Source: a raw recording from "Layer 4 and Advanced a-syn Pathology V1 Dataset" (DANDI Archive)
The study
Alpha-synuclein preformed fibrils, which seed Lewy-like aggregates, were injected into mouse primary visual cortex (V1). Neuronal calcium was then imaged there in vivo, to follow layer 4 activity 3-6 months after injection and, in another mouse line, activity at an advanced stage of pathology.

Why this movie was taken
It is one of many runs, a spontaneous-activity run (not labelled as visual stimulation) in live Scnn1a-Cre:GCaMP8s mouse 1160, 3 months after injection. The file does not say whether this mouse received fibrils or was a control. Two-photon imaging shows GCaMP8s, a calcium indicator targeted mainly to layer 4 excitatory neurons; it brightens when they fire and does not label aggregates. Left: fluorescence at fixed contrast. Right: same field, rise above each pixel's 30th percentile in this clip, 0% (black) to +66% (white); fine speckle is noise and embossed edges are tissue motion. Imaged at 10 Hz, four raw frames averaged per movie frame (0.4 s); 150 frames, 0-59.6 s, raw frames 380-979 of 3000. Frames were rigidly aligned, downsized and smoothed; bleaching was not corrected. Scale not recorded; the view may be rotated or mirrored. The clip was not chosen for its content.

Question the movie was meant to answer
What spontaneous calcium activity, if any, occurs in this V1 field, and where, when and how coordinated is it?

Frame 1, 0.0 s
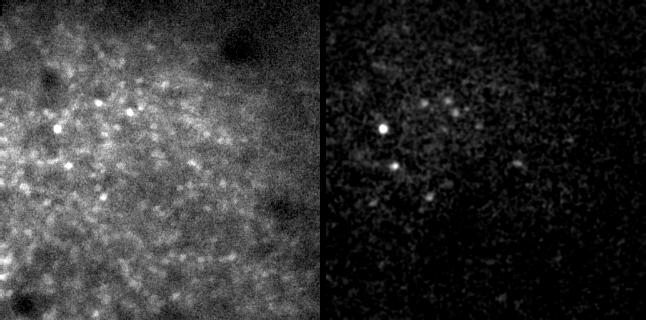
The tissue is primary visual cortex of a live mouse, where layer 4 excitatory neurons receive visual input from the thalamus, excite one another, and pass activity mainly to layer 2/3. Local inhibitory cells restrain them but should be largely unlabelled here. When a labelled neuron fires, calcium enters through voltage-gated channels and binds GCaMP8s, which brightens quickly and fades over some hundreds of milliseconds or longer, so each spot reports recent spiking. Without a labelled visual stimulus, the run probes ongoing activity driven by thalamic input, recurrent circuits and behavioural state. Fibril-seeded alpha-synuclein could alter that balance, but this animal's treatment is unknown and aggregates are not visible.

At this moment the population is sparsely active. One neuron stands far above its own baseline, a second is clearly raised, and a handful of scattered others are modestly raised, while most labelled cells stay near baseline within the hazy glow of out-of-focus cells and neuropil. Some cells bright in raw fluorescence show only a modest rise, so they probably have high resting signal or stay active through much of the clip. The dark, rounded gaps are probably blood vessels, which lack indicator. One frame cannot show whether the active cells are coordinated.

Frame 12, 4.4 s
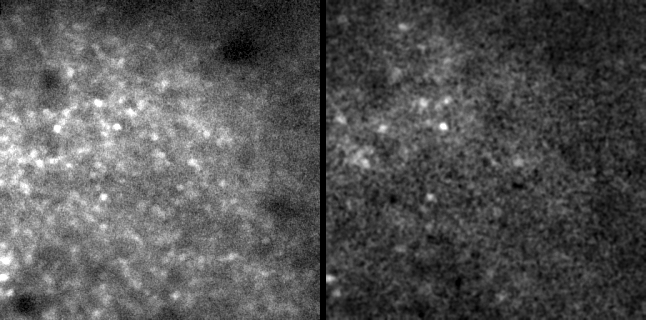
Activity passes between individual neurons here, on top of a weak rise shared across the tissue. The strongest initial cell stays high for about 4 s, then falls to roughly two-thirds of that rise within one frame, by 4.4 s. GCaMP8s normally fades faster than that, so this cell probably fired repeatedly before slowing. The second raised cell is already fading by 1.6 s, so the two do not turn off together. A neighbour to their right is faintly raised from about 1.6 s and jumps at 4.0 s to become the brightest responder at 4.4 s, just as the first cell drops, while a small cluster near the left edge rises around 2.4-2.8 s, dips, and rises again.

That cluster's two rises coincide with a diffuse lift, broadest at 4.4 s in the densely labelled half. This could be shared input exciting many dendrites and axons at once, perhaps with a change in arousal. The fine pattern of labelled tissue is unchanged as the field brightens, so a shift in focal depth is an unlikely cause. The staggered timing of the bright cells argues against one synchronous burst.

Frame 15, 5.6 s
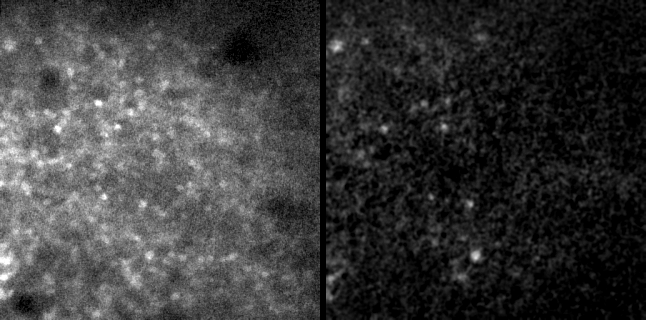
The shared activity subsides while a few different neurons switch on, so these cells' firing is not simply tied to the diffuse rise. The lift retreats to the densely labelled upper-left tissue by 4.8 s and, after a small rebound, is much reduced by 5.6 s. The brightest responder and the left-edge cluster fade with it over about a second, in line with spiking slowing and calcium being cleared, though some continued firing could be stretching the decay.

Against this falling background, a neuron in the lower half rises at 5.2 s and strengthens at 5.6 s. A second cell above it and another near the upper left corner are clearly raised only by 5.6 s. These scattered cells probably receive different combinations of thalamic and recurrent input, and their near-coincidence could be chance. The sparsely labelled right side also darkens, so out-of-focus neuropil probably contributes to the shared fall. Sharp rises confined to single cells are harder to explain that way.

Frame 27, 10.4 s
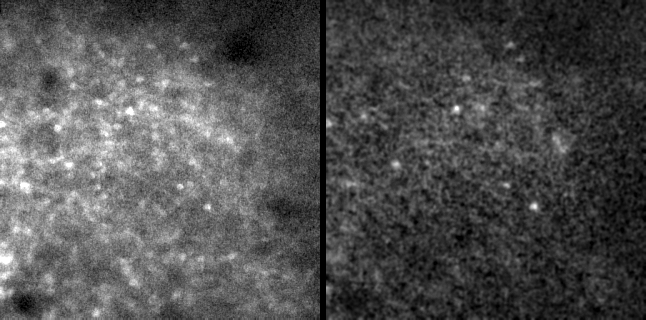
The network sinks into a real lull and then re-engages, with a mostly different set of neurons standing out. The lower-half neuron stays high through about 7.2 s and fades by 8.8 s, and the cell above it fades sooner. The upper-left cell that led at 0.0 s stays modestly raised through the lull, so it probably kept firing when shared activity was lowest, at 8.8 s, when only about three cells in the whole field stand out.

A diffuse rise appears across the middle of the field at 9.2 s as several scattered neurons come up together; it dips at 9.6 s while they stay raised, then returns. At 10.4 s it has spread, strongest in the upper half. Two of these neurons remain bright, one of them the second cell active at 0.0 s; another fades, and a new cell in the upper centre becomes one of the two strongest. Recruitment is therefore loosely grouped but staggered, as expected if a shared thalamic, recurrent or arousal-linked drive tips different cells over threshold at different moments.

The sparsely labelled side brightens too, so much of the diffuse rise probably comes from out-of-focus tissue.

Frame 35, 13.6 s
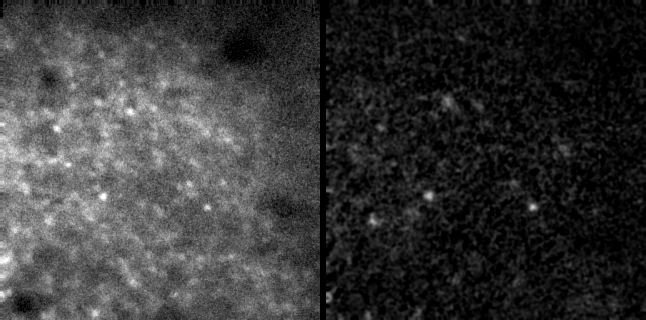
The active set turns over while the shared rise persists, and the shared signal then collapses with a few neurons still firing. The upper-centre neuron and the one to its lower left peak around 10.8 s and are fading by 11.6 s. By then the upper-left cell that led at 0.0 s has strengthened again, and another neuron has switched on below it near the middle. The latter stays up through 13.6 s, probably through repeated firing, since one brief burst should decay sooner.

A right-of-centre cell peaks at 12.0-12.4 s, while its lower neighbour dims and then brightens again, consistent with two firing bouts. Nearby labelled neurons are therefore not locked together, even within a shared active period.

At 13.6 s the diffuse signal drops across the field, yet the cell near the middle, the right-of-centre neighbour and a newly risen lower-left neuron remain up, and the upper-left cell is weaker. The smeared cells at 13.2 s show brain motion, so small changes around that moment and the brief edge flashes are uncertain.

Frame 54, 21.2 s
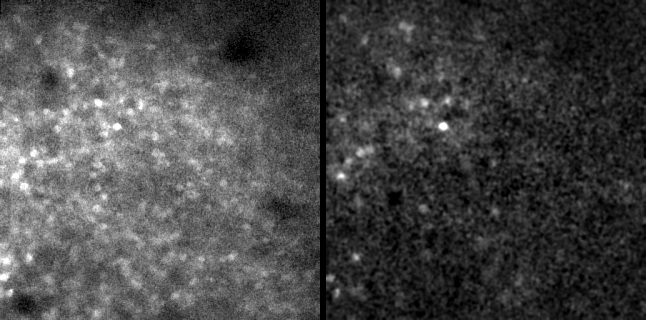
The shared signal falls away while a few neurons keep firing, and the network then re-engages mainly in the densely labelled left and upper-left tissue. The diffuse signal has nearly vanished by 14.0 s and, after a small rise at 15.2-15.6 s, is low again at 16.0 s. This is less of a lull in spiking than the one near 8.8 s, because about six to nine cells still stand above their surroundings. The neuron near the middle, on since 11.6 s, stays raised almost without a break through 18.4 s and is about half spent by 18.8 s: one bout of roughly 7 s, probably held up by repeated spiking, that ignores both the loss and the return of shared signal.

A left-side cluster stirs from about 15.2 s, peaks at 17.6-18.0 s and stays raised, with its strongest member shifting to a cell nearer the edge by 21.2 s. An upper-left neuron, the one that led at 4.4 s, strengthens steadily to become the brightest cell, suggesting sustained or accelerating firing. Neighbours above it join at 21.2 s as the local diffuse signal lifts. This regional grouping suggests shared input or local recurrent excitation, though dense labelling there favours seeing it.

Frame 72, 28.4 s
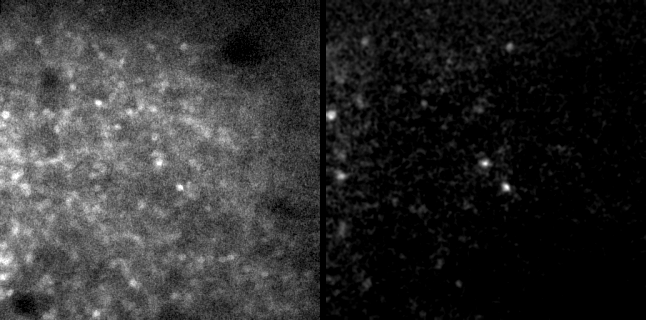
The upper-left group keeps firing for several seconds with members joining and leaving in turn, then the shared activity collapses just as two other neurons appear. The brightest cell stays high through 26.0 s and fades by 27.2 s; its neighbour above strengthens by 22.4 s and outlasts it. Such long plateaus probably need repeated spiking, not one slowly decaying burst. A cell near the upper-left corner peaks at 23.6 s, another toward the top at about 26.0-26.4 s, while most of the left-side cluster weakens. The group seems to share a permissive drive, but each cell fires on its own schedule.

A left-edge neuron is strongly raised at 27.2 s and still up at 28.4 s, when the diffuse signal has nearly vanished and two central neighbours have risen sharply together. Those two may share input. The drop spans the sparsely labelled side too, but the fine labelled pattern holds through it, so a focal shift probably did not bring these cells into view.

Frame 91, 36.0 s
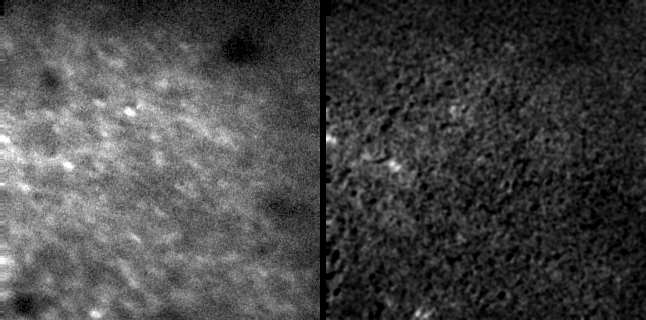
The shared signal vanishes while a few scattered neurons stay active, others join, and the brain then moves. By 29.6 s the diffuse signal has nearly gone, and the central pair has dimmed from its 28.4 s peak but is still clearly raised. A neuron left of centre starts rising in this silence, is clear at 30.8 s and stays near its peak from 31.2 to 32.8 s, so strong local firing does not need a visible shared rise.

The upper central neuron re-brightens at 31.2 s, and its partner with it, more weakly; both are high at 32.8 s. The upper cell then fades by 34.8 s while the partner outlasts it. Their joint rise at 28.0-28.4 s fits shared input, but later they vary separately, so any shared drive sets each cell's level loosely. A top neuron builds from 31.2 s to about 34 s. A weak diffuse rise at 33.6 s accompanies it and a lower-central neuron, then collapses by 34.8 s. The left-of-centre cell also fades, while a neighbour just above it switches on.

At 36.0 s streaked cells show tissue motion, probably from the animal moving. The field-wide rise could reflect movement-linked arousal, but the smear at that moment means it is not secure evidence of recruitment.

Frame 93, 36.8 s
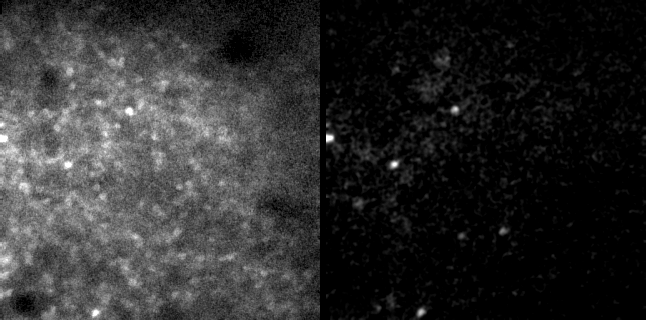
A handful of neurons keep firing through the brain movement, while the field-wide rise that came with it vanishes. The left-edge, left-of-centre and bottom-edge neurons, already raised but smeared at 36.0 s, are compact and bright at 36.4 s and still strong at 36.8 s. The left-of-centre cell here is the neighbour that switched on at 34.4-34.8 s. Their signals are therefore probably real calcium rises, most likely sustained by repeated spiking, though the edge cells are more vulnerable to displacement. The upper-central cell also stands out more clearly once the tissue steadies.

A lower-central neuron is evident by 36.4 s and weaker at 36.8 s, when a dimmer neighbour is visible, whereas a small left-side response fades.

The diffuse signal stays raised at 36.4 s, then collapses within one frame even on the sparsely labelled side. The fine labelled pattern is the same before and after, so a change of focal depth is unlikely once the tissue has steadied. A brief change in diffuse calcium or in light reaching the field would both fit, and GCaMP8s is fast enough that the speed alone does not separate them. A faint patch left in the upper centre may be local neuropil activity. Arousal may have accompanied the movement, but these frames do not establish it.

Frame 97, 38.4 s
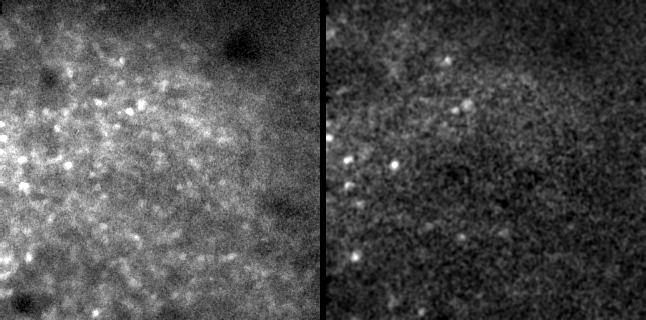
The network re-engages after the movement, with new neurons on the left joining as some earlier responders fade. The field is almost silent at 37.2 s apart from the holdovers. Two left-side cells emerge faintly at 37.6 s and are strongly raised by 38.4 s, when a lower-left neuron also appears abruptly. A top neuron sharpens over the last two frames. The left-of-centre cell stays bright throughout, probably through continued spiking, while the left-edge and bottom-edge cells weaken. Shared excitatory drive could explain the grouped recruitment on the left, although the cells do not peak together.

The upper-central neuron and its upper-right neighbour seem to trade places: the neighbour shows at 37.6 s, blurs at 38.0 s and is clear at 38.4 s, as the first dims, recovers and dims again. A small focal shift could produce that alternation, so it is weak evidence for handover of firing. The diffuse rise also reaches the sparsely labelled side, leaving its neuropil contribution uncertain.

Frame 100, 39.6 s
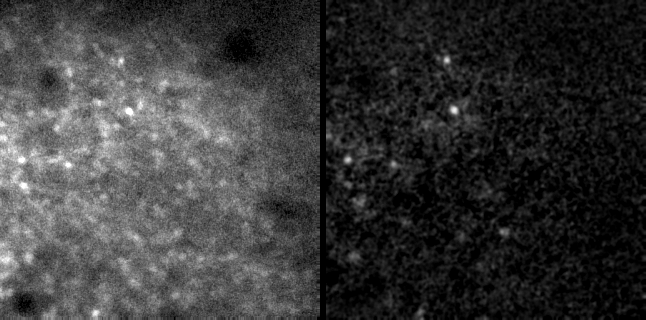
The shared rise peaks and collapses again, while firing passes from the left-side neurons to an upper-central pair. The diffuse signal strengthens at 38.8 s, mostly in the upper half, as the upper-central neuron and its upper-right neighbour brighten together. The neighbour then fades sharply, while the first cell peaks at 39.2 s and stays up at 39.6 s. Their overlap shows the two can be raised together, so a focal shift trading one for the other does not explain the whole sequence.

The lower-left neuron, at its peak at 38.4 s, weakens by about a quarter at 38.8 s and is down to a third by 39.6 s, consistent with a brief burst followed by calcium clearance. The left-of-centre cell holds through 39.2 s and then drops, so its long bout, about 5 s, probably ends here. The top neuron and one left-side cell outlast the diffuse collapse, and a lower-central neighbour remains modestly raised. Some cells therefore keep firing, or are still clearing calcium, after shared drive wanes, although the field-wide darkening makes every cell look dimmer than its own firing would.

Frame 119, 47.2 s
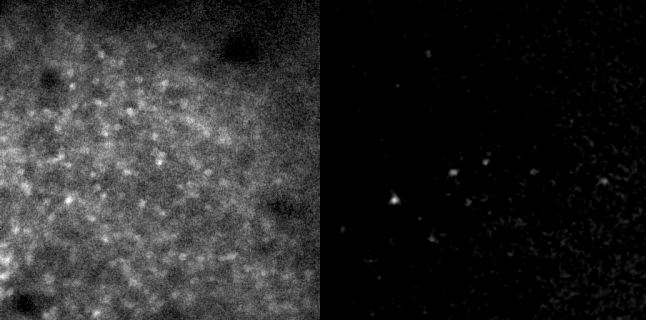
The network goes through a broad rise with further brain movement, a true near-silent lull, and then a sparse re-engagement. Cells smear again at 40.4-41.6 s, so the tissue moved a second time. A lower-left neuron is strongly raised at 40.8 s, drops by about a third in the next frame and lingers to about 42.4 s, while the upper-central cell stays up. The diffuse rise is now strongest toward the lower right, with several modestly raised cells there at 42.0 s once the tissue has steadied. Shared excitation, perhaps with movement-linked arousal, could explain this, but frames this close to motion are weak evidence.

By 43.2 s the rise has collapsed, leaving mainly a bottom-edge neuron, a faint upper-central one and a weakly raised left-of-centre neuron. Only one to three cells in the field stand out through 45.2 s, so here firing itself is at a low. The left-of-centre neuron, which was also active at 30-34 s, holds weakly through the silence and is strongly raised by 46.0 s alongside a central neuron. The central cell dims by 46.8-47.2 s, while its upper-right neighbour and another cell to the right stand out. A far-right neuron is raised at both times, so activity also reaches the sparsely labelled side. These cells remain visible as the diffuse signal vanishes, suggesting individually timed firing under, at most, loose shared drive.

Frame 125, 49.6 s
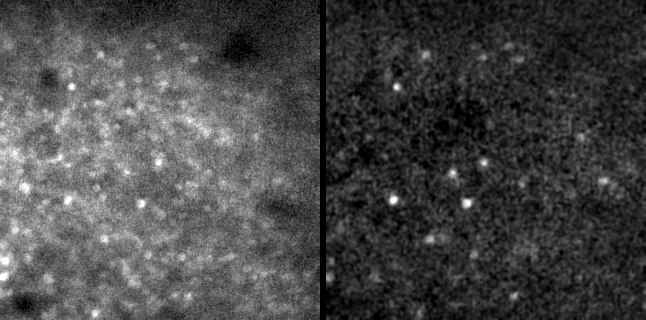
A sparse set of neurons holds its activity for over 2 s and gains members, rather than handing over quickly as in several earlier bouts. The left-of-centre neuron stays strongly raised throughout, and the central cell, its upper-right neighbour and the far-right cell remain visible. This probably reflects repeated spiking, since calcium from one brief burst should have largely cleared.

A lower-central neuron joins in steps: it is faint at 47.2 s, clear by 48.4 s and among the strongest by 49.6 s, as expected if successive spikes add calcium faster than it is cleared. An upper-left neuron emerges by 48.4 s, dims slightly at 49.2 s, then brightens sharply at 49.6 s, when a few top cells also appear faintly. About twice as many cells stand out at 49.6 s as at 47.2 s, so this is real recruitment.

Shared excitation or arousal could keep these distant cells active together, each on its own schedule. The diffuse signal dips at 48.4-48.8 s and then lifts even on the sparsely labelled side, so the weakest late recruits may partly reflect that general lift.

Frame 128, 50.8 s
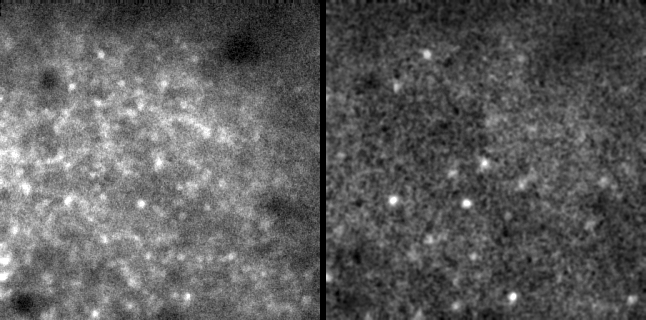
The sustained group starts to break up as a diffuse rise builds, so its members do not share one off-switch. The left-of-centre and lower-central neurons stay strongly raised, now probably through continued spiking, and the central cell's upper-right neighbour also holds. The central cell itself weakens by 50.8 s, and the far-right cell dips within brighter surroundings. The upper-left neuron, sharply raised at 49.6 s, falls to a little over half by 50.4 s and then stays there, fitting a brief burst on top of weaker continued firing, whereas a cell above it stays bright. A neuron near the bottom edge, modestly raised for a couple of seconds, climbs at 50.4 s and is among the strongest by 50.8 s.

The diffuse lift is field-wide: by 50.8 s tissue fluorescence is about 13-19% above its typical level everywhere, slightly more on the sparsely labelled side, with the upper-left tissue lagging a little. Such a broad lift fits widespread calcium in dendrites, axons and out-of-focus cells under a shared drive, but some change in overall brightness could be mixed in. It says little about a local source.

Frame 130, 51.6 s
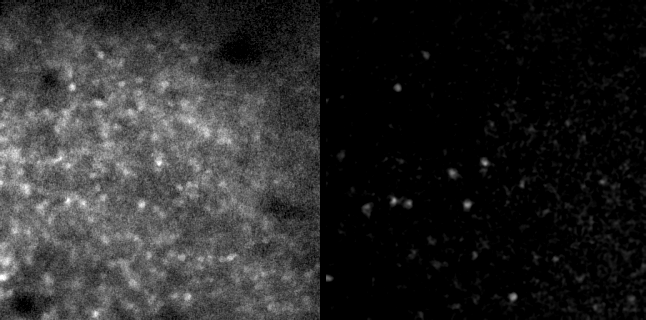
The network recruits a local group on the left just before the shared signal collapses. At 51.2 s two neurons flanking the left-of-centre cell appear, one immediately beside it and one farther left. The central cell regains strength next to its upper-right neighbour, suggesting renewed spiking, although steadier tissue than at 50.8 s could sharpen it too. The upper-left neuron holds while the cell above it wanes. The left trio may share thalamic or recurrent input.

By 51.6 s the diffuse signal has fallen almost everywhere and every active neuron has dimmed, yet nearly all still stand out against their surroundings, about a dozen of them. Such different cells, some newly recruited and others seconds into their bouts, are unlikely to have stopped together within 0.4 s. The fine labelled pattern is unchanged, so the tissue has not moved out of focus. Instead the whole field has darkened under the cells, through a drop in diffuse calcium, a change in overall brightness, or both. The dimming is therefore not good evidence that firing ended.

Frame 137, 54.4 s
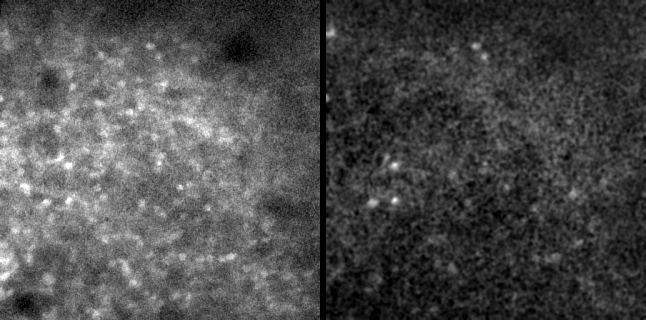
The long bout winds down gradually, leaving a few weakly active neurons, and a left-side group then switches on abruptly. Much of the darkness from 52.0 to 53.6 s is a drop in the field-wide signal. Relative to their surroundings the earlier responders decline smoothly, with no sudden stop at 52.0 s and no restart at 52.4 s: about eight cells still stand out at 52.8 s and four at 53.6 s. The left-of-centre cell and the central pair persist weakly throughout, while the lower-central and bottom-edge cells are nearly spent by 53.6 s, consistent with firing slowing and calcium being cleared.

At 54.0 s the left-of-centre cell and one to its left are strengthening. By 54.4 s both are strongly raised, joined by a neuron above them and an adjacent top pair, whereas the central pair stays weak. This selective grouping suggests local shared or recurrent drive, acting partly on a cell that had never fully fallen silent.

The diffuse signal also jumps within 0.4 s, even on the sparsely labelled side. Cells stay compact and the labelled pattern is unchanged, so movement is not responsible. Neuropil activity is a plausible source, with some change in overall brightness not excluded.

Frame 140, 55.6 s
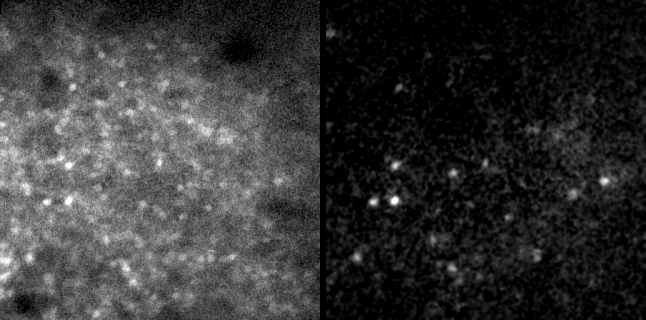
The left trio keeps firing while other neurons join across the field, so the episode grows from a local group into a loosely coordinated, distributed one: about 10 cells stand out at 54.4 s and 19 at 54.8 s. The left-of-centre cell and its two companions stay strongly raised, probably through repeated spiking. The central cell brightens at 54.8 s and peaks at 55.2 s, when its upper-right neighbour becomes clearer, so this previously weak pair re-engages late. On the right, the nearer of two neurons leads at 54.8 s, but the far-right cell overtakes it by 55.2 s and stays bright. A lower-left neuron emerges over the last two frames, and a lower-central neuron climbs steadily through the interval. By contrast, the top pair fades from 54.4 s and is nearly gone by 55.6 s, consistent with a brief burst and calcium clearance.

The diffuse signal dips, partly returns, then collapses at 55.6 s, with a faint patch remaining right of the upper centre that may be regional neuropil activity. The number of active neurons does not fall with it, so their activity outlasts whatever produces the field-wide glow.

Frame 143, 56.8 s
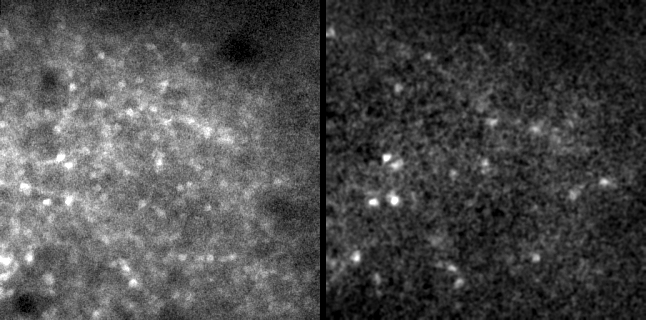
The left trio and many other neurons keep firing through a brief dip in the field-wide signal, then the group gains a neighbour as activity picks up further. The diffuse signal nearly vanishes at 56.0-56.4 s, yet about 15 cells still stand out, so this is not a lull in spiking. The left-of-centre cell stays strong and its left companion persists, probably through continued spiking. The upper member weakens slightly by 56.4 s. A cell immediately beside it, only faint at 56.0-56.4 s, becomes one of the brightest by 56.8 s. Both are then visible side by side, so this looks like recruitment of a separate neuron, perhaps through shared input or local recurrent excitation.

The lower-left neuron dips at 56.0 s and recovers by 56.8 s, consistent with renewed firing, and a lower-central pair is raised. The central cell dips at 56.8 s as its upper-right neighbour and two cells farther up and to the right brighten, so the response is selective.

The diffuse signal jumps within 0.4 s, including on the sparsely labelled side. That general lift could inflate the weaker recruits, but the strongest ones rise well above their own surroundings.

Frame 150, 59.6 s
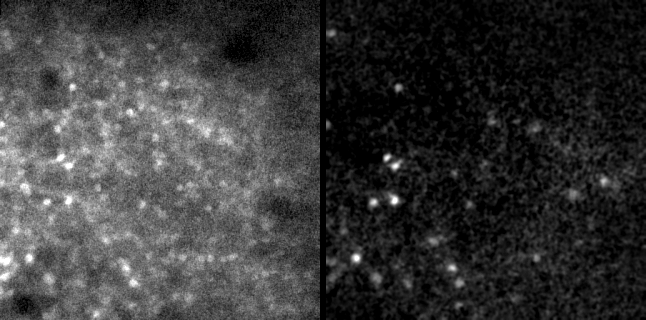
The network reaches its busiest spell of the clip and is still active when the clip ends, even though the shared glow has faded. About 26 of 100 tracked neurons stand out at 57.6 s and 20 still do at 59.6 s, against two or three in the true lulls near 8.8 and 44 s. The diffuse signal crests at 57.2 s, most clearly in the upper centre, wanes after 58.4 s and is low by 59.6 s, so neuronal firing again outlasts the shared rise. The cells up and to the right of centre crest at 57.2-57.6 s and fade partly with it, as expected if they depended more on that shared drive.

The left-of-centre cell and its left companion have now stayed raised for over 5 s, probably through repeated spiking supported by shared input or recurrent excitation. Beside them, the recruited neuron weakens while its partner recovers, so they draw level at 59.6 s. The lower-left neuron strengthens, a lower-central pair already raised earlier brightens to 58.4 s and persists, and several right-side cells remain up.

Overall, this field shows sparse, locally grouped firing that is loosely coordinated: the number of active cells waxes and wanes together more than independent firing would predict, without one burst recruiting most cells. Nothing here ties that pattern to alpha-synuclein.

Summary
Layer 4 excitatory neurons in V1 combine thalamic input with excitation from one another under local inhibition. Spiking admits calcium, which GCaMP8s reports, so bright cells mark recent firing. Throughout the clip only a changing minority stood out, usually 5-20 of 100 tracked cells. Scattered neurons were active at 0.0-5.6 s, and firing fell to two or three cells near 8-8.8 s. A looser episode followed at 9.2-13.6 s. From 14 to 16 s the shared glow vanished but several cells kept firing; left and upper-left groups were then active until about 27 s, with members joining and leaving in turn. The glow was lost again at 29-31 s with a few cells still up. The brain moved at 36.0 s and again at about 40.4-41.6 s; between, left-side and upper-central cells fired. A true lull at 43-45 s left one to three cells. From 46.0 to about 52 s a sparse, distributed set stayed active for seconds and then wound down gradually. A left group strengthened at 54.4 s, others joined, and the clip ended in its busiest spell, with 26 cells up at 57.6 s and 20 at 59.6 s.

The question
The movie answers this largely. Spontaneous activity clearly occurs, as compact single-cell rises that often last seconds. About three-quarters of the strongly active cells lie in the densely labelled left half, where more neurons can be detected, but the right side takes part at 9-14 and 46-59.6 s. Coordination is loose. Members of local groups start and stop separately, pairwise correlations average only a few hundredths, slightly higher for near neighbours, and no burst recruits most cells. Yet the number of active cells varies over seconds about twice as much as when each cell's trace is shifted independently, even without the smeared frames, so the population does share slow periods of more and less firing. The whole field also brightens and dims by up to about 20% within a second or so. The fine labelled pattern is preserved through this, so focal shift is not the main cause, but how much is neuropil calcium and how much is brightness is not settled. With treatment unknown, nothing can be attributed to alpha-synuclein. In another model, nine months after striatal fibril injection, layer 2/3 of somatosensory cortex showed more spontaneous activity and synchrony [PMC8643497], so a matched control would be needed to judge this field.

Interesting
1. Some neurons are reused. A left-side cell raised at 0.0 s is bright again at 9-13, 34-40 and 54-59.6 s; the leader at 4.4 s leads again at 21-26 s; a left-of-centre cell fires at 30-34, 43-53 and 54-59.6 s; and a lower-left cell recurs at 21.2, 38.4 and 59.6 s. A few excitable or strongly driven neurons could carry much of the activity. Confidence is fairly high for the recurrence, low for the cause; track identified cells through all 3000 frames and compare event rates with shuffled data.

2. Several neurons stay raised for seconds, including about 7 s near the middle from 11.6 s and the left group's core from 54.4 to 59.6 s. Recurrent excitation or sustained thalamic drive could maintain repeated spiking. I am fairly confident of the long signals, less so of the cause. Calibrate with simultaneous electrical recording, then silence thalamic input.

3. The diffuse signal collapses while selected cells persist, as at 14.4, 30 and 52 s, so dark moments need not be silent ones. From dark to bright moments the labelled texture brightens only about half as much as the field as a whole, which is hard to explain by illumination alone and favours a smooth contribution from neuropil and out-of-focus cells, perhaps following arousal. Confidence is moderate. Test with a calcium-insensitive structural marker, volumetric imaging, and pupil and running records.

